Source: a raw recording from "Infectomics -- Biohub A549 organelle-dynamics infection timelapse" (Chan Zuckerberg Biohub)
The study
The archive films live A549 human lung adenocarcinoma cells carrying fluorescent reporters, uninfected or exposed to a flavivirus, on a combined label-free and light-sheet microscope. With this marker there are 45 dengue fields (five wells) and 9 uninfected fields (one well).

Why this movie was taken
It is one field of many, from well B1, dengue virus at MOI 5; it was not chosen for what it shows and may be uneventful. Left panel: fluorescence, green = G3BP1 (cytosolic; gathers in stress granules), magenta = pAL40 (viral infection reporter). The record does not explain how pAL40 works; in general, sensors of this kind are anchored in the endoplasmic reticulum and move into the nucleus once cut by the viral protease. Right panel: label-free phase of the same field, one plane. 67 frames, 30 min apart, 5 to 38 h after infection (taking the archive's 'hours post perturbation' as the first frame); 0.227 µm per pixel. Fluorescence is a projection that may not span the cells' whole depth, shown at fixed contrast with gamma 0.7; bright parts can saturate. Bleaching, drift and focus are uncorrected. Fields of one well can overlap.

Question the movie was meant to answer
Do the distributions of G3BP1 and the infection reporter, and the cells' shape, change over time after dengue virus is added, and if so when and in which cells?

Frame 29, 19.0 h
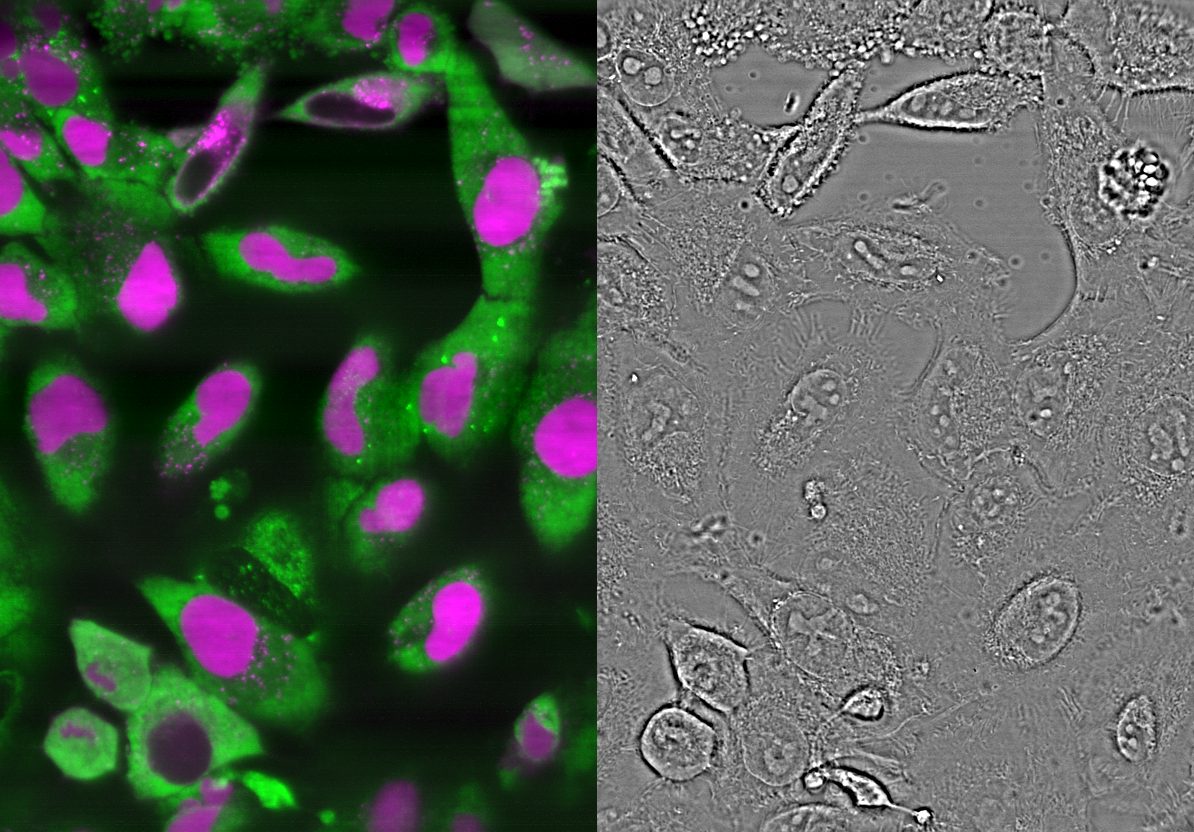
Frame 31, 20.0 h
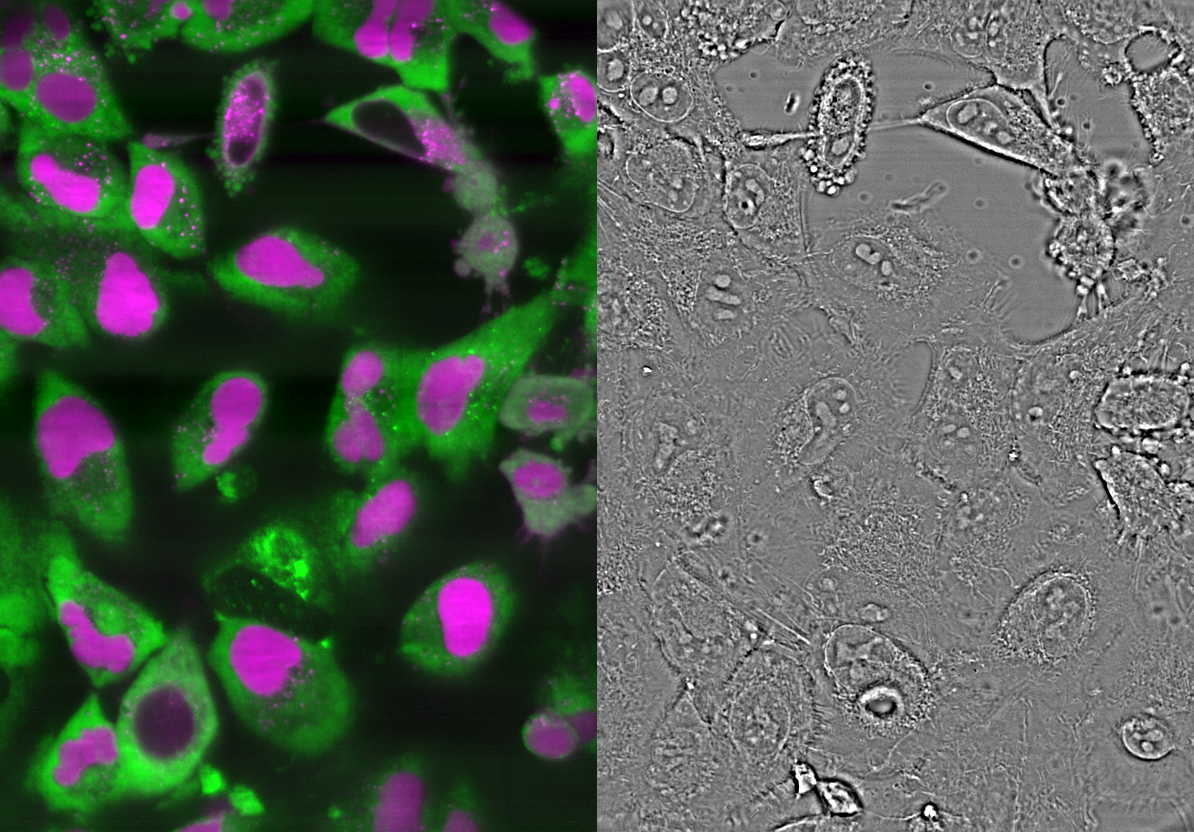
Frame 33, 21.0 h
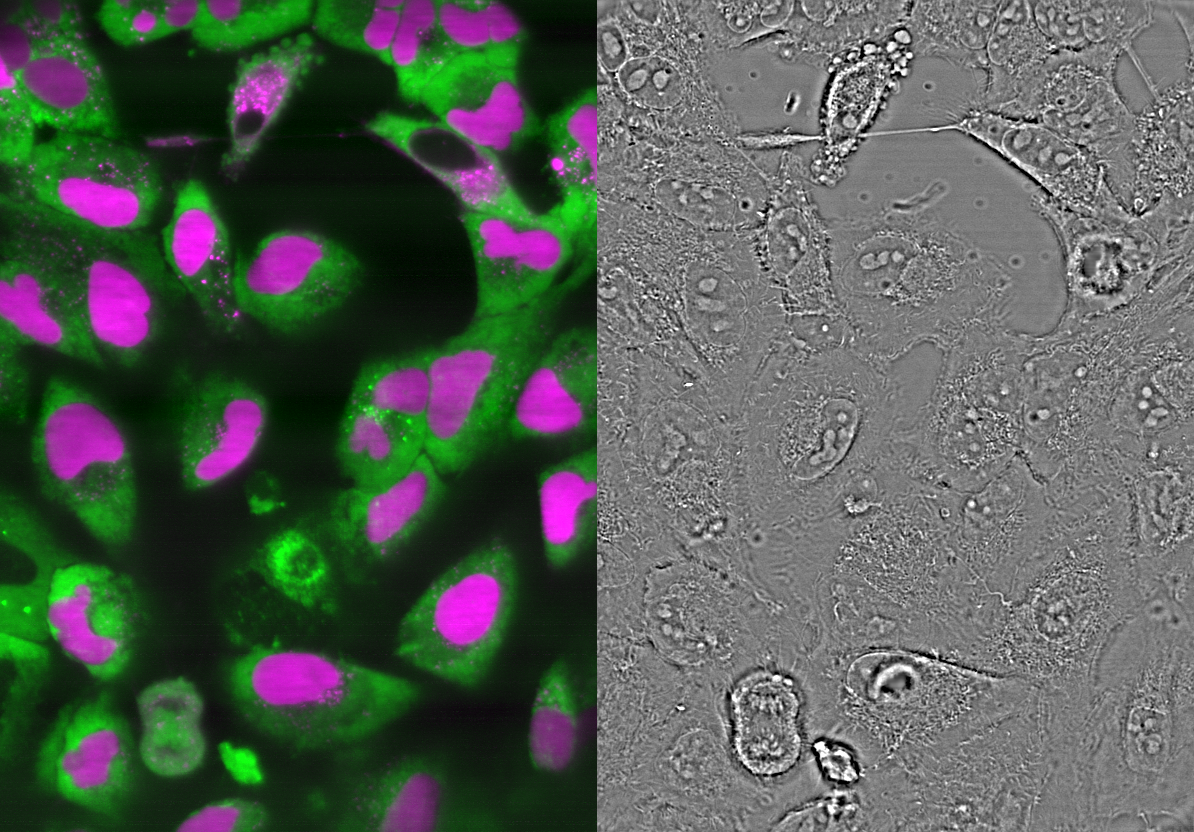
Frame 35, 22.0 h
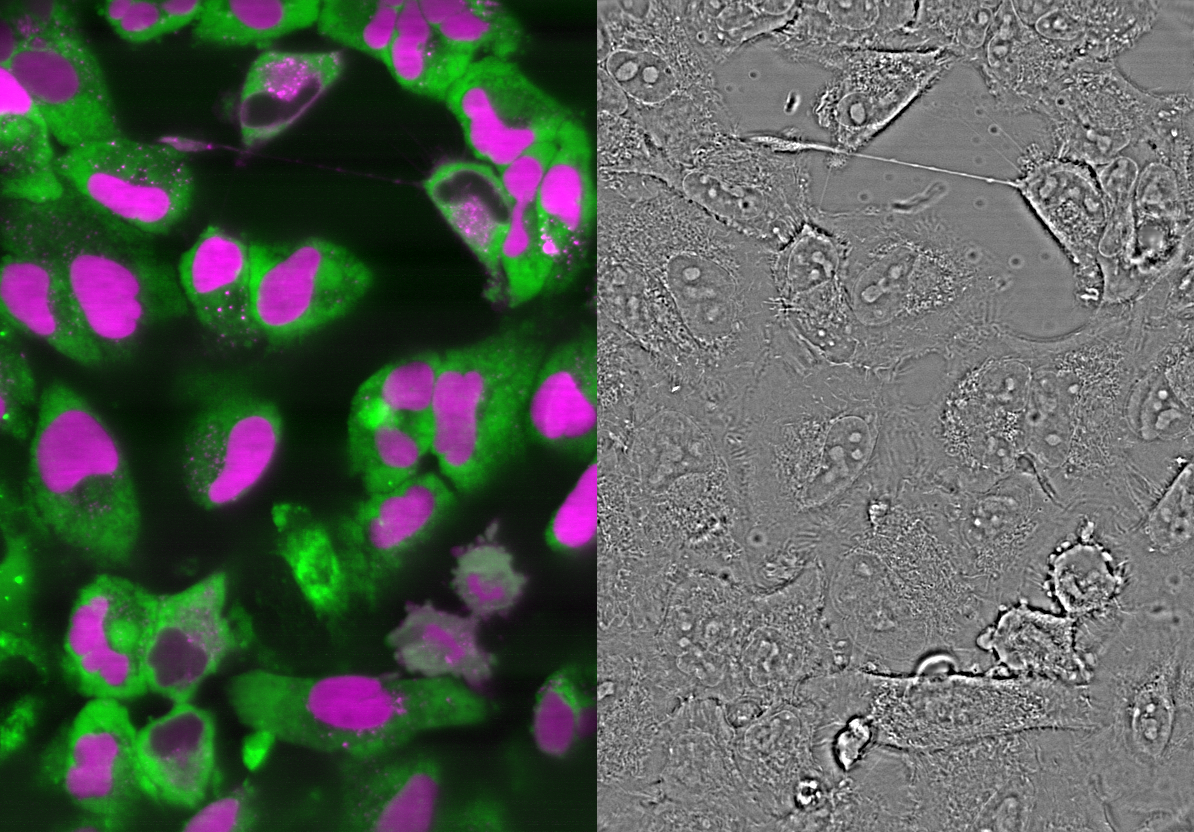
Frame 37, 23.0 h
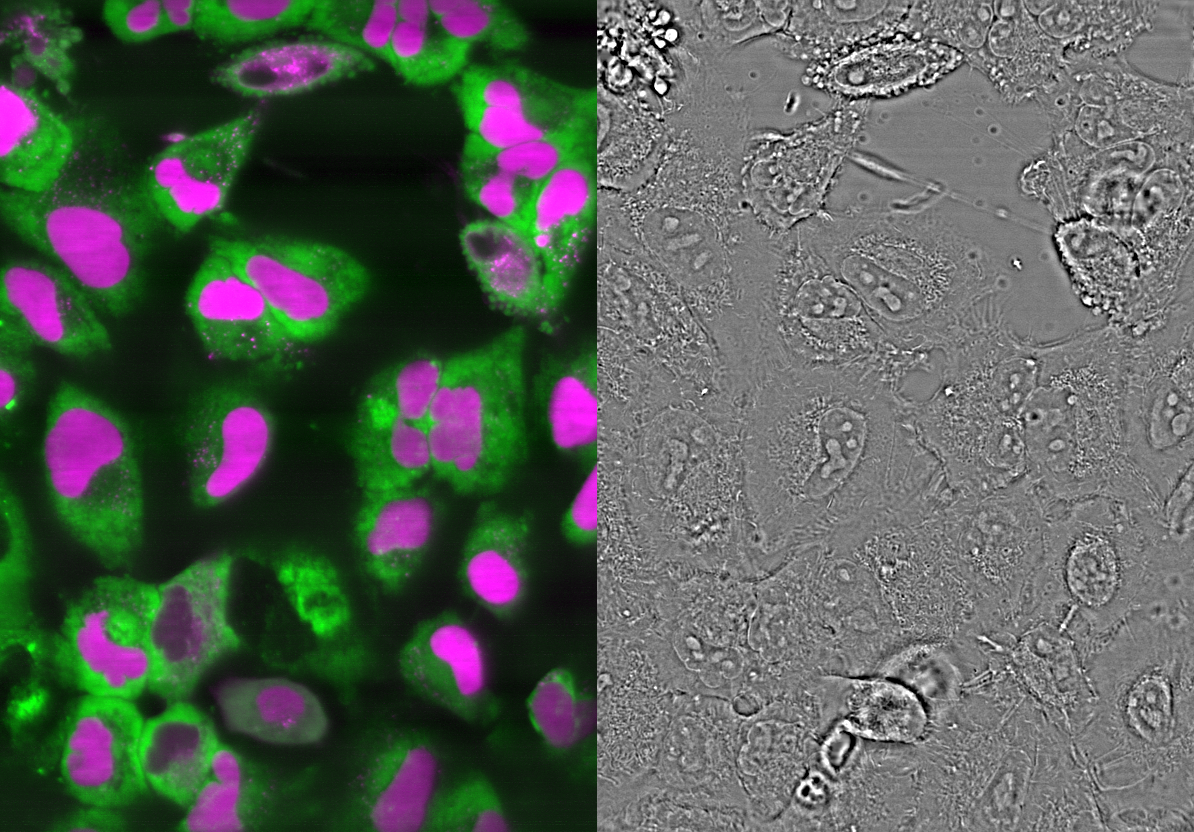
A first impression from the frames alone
One infected-looking cell probably forms G3BP1 foci twice, about 15 h apart. Seen: compact G3BP1 foci appear at 19.0 h, shrink to specks by 20.0 h and largely fade by about 21 h. Following the same nucleus as it moves along the margin gives mostly diffuse G3BP1, then a juxtanuclear patch at about 29.5-34 h, then new foci from 34.5 h that grow to 38 h. The notes treat these as two separate cells. Established: with hepatitis C virus and interferon, stress granules can cycle through PKR and eIF2alpha phosphorylation and dephosphorylation. Inference: dengue-infected A549 cells may have stress-recovery-stress cycles, so a fixed time point would miss past episodes.

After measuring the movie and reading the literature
Dengue-exposed cell forms G3BP1 granules twice
In dengue-exposed cultures, three tracked cells (one here, two in another well) gathered the protein G3BP1 into bright granules, lost them for hours and formed them again, so a snapshot could miss earlier episodes.

What cannot be tested comes first: this record has one granule marker and no measure of translation or eIF2alpha phosphorylation, so the nature of the foci, their cause and the proposed PKR-GADD34 cycle remain inference.

What is seen is that the named cell forms G3BP1 foci in two episodes. It is a product of a division at about 17 h. Its nucleus was followed through every later frame, with drift-corrected overlap of 0.47-0.97; the jump at 25 h is a shift of the whole field, and at the crowded step near 31 h its reporter level differs clearly from the two nuclei it touches. An automatic tracker made the same link.

Foci appear at 18.5-19 h, reach 7 strong ones at 20 h and are gone by 21-21.5 h. At 35 h about 20 strong foci appear within one frame and persist to the end. The interval between is securely clear only to about 28 h: later a bright patch beside the nucleus, near saturation, could hide foci, and it gives way to foci at 35 h. Automatic counts in the gap are not zero (up to 3 strong, and 6 beside a dying neighbour); by eye these are blebs and neighbours. The foci carry no reporter signal. Projection depth could hide granules; the nuclear edge softened by up to 20% in the gap, which makes this unlikely but not impossible. Frames are 30 min apart, so shorter episodes are invisible.

Recurrence was confirmed in 3 cells: this one and two in well B2, one of them an unmistakable multinucleate cell with three bursts. None was found in well A3 or the one uninfected field opened. The control is weak: 10 long tracks, 3 of which passed the focus threshold and were not inspected. Focus density rose in three of three dengue fields and fell in the uninfected one, but that measure includes blebs and debris and the control started highest. Other cells contributed to field-wide rises at some onsets, so a shared trigger is not excluded.

Stress granules are the likeliest reading. RNase L-dependent bodies, also G3BP1-positive in A549 (PMC7008361), are a live rival, and the first episode may reflect the recent division or a local event shared with two touching neighbours. Intervals of about 6-16 h are irregular, so 'recurrent' is safer than 'cycling'.

The principle is known: Roth et al. report that their group saw 'few sporadically oscillating' granules in dengue-infected Huh7 cells (PMC5225315); the original could not be opened. New here are a few A549 examples with long, irregular intervals. A second marker and a translation reporter across all 45 fields would settle identity and frequency.

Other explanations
1. RNase L-dependent G3BP1 bodies in one or both episodes (A549 make them after dsRNA, PMC7008361): not excluded, about 20-25%.
2. First episode is post-mitotic or local and not viral: division at about 17 h, and two touching neighbours also gained foci at 19-20.5 h. About 20% for this cell. B2 cells show no division in the frames viewed before their first bursts (from frames 18 and 33).
3. G3BP1 stayed condensed in the juxtanuclear patch from about 28 h and then dispersed into foci, so the second 'onset' is a redistribution: about 25%, not excluded. The left neighbour's foci also gathered into such a patch before it died at 23.5 h. The clear interval 21.5-28 h would still separate the episodes.
4. Foci outside the imaged volume during the gap: about 5-7%; sharpness fell up to 20%, but neighbours show foci then.
5. Identity swap: about 2-3%.
6. Field-wide technical event: totals for main frames 25-30 are 46, 43, 35, 48, 59, 58, no clear jump at the first onset; frames 60-62 are 79, 130, 109, a rise of 51 of which about 19 are this cell, so a partial field component at the second onset is not excluded. In B2 the field total also rose at frames 33-35 (39, 76, 115) and 64-65 (48, 90), with other cells contributing. At B2 frame 21 only one cell responded.
7. Pre-death aggregation: fits B2 cell 1's second episode; this cell was alive at the last frame.

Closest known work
Nearest opened: PMC5225315, Roth et al. 2017, which states that the group 'found previously that infection of Huh7 cells with DENV induced few sporadically oscillating SGs' (citing Ruggieri 2012). Same: dengue, granules recurring in time. Differs: Huh7, and its own eIF3B staining detected no granules in dengue-infected cells. Left as new: individual A549 examples (3 cells) with long, irregular intervals.
PMC3873964 (Ruggieri 2012): tried, not openly available, so what it shows for dengue is known only by citation.
PMC4996823 (opened): summarises its hepatitis C + interferon cycling with GADD34; other virus, and interferon added.
PMC7008361 (opened): RNase L-dependent G3BP1 bodies in A549, a rival identity; mentions a GADD34 disassembly model.
PMC13497286 (opened): live G3BP1 in MHV and SFV; granules form then dissolve; no dengue.
PMC13431589 (opened): review; dengue interferes with granule assembly.

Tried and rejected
First focus counter counted margin blebs and was replaced. First survey run printed nothing. Second main-movie candidate (frames 40-60) not inspected, not claimed. Two B2 tracks are one multinucleate cell, counted once. Reporter puncta rejected as the foci; focus loss judged unlikely, not excluded. Not run: inspection of the 3 uninfected tracks above threshold; a frequency estimate across the 45 dengue fields. My earlier draft gave a focus-free gap of about 14 h, which was too wide, and mislabelled frames 25-30 as 26-31; both are corrected.

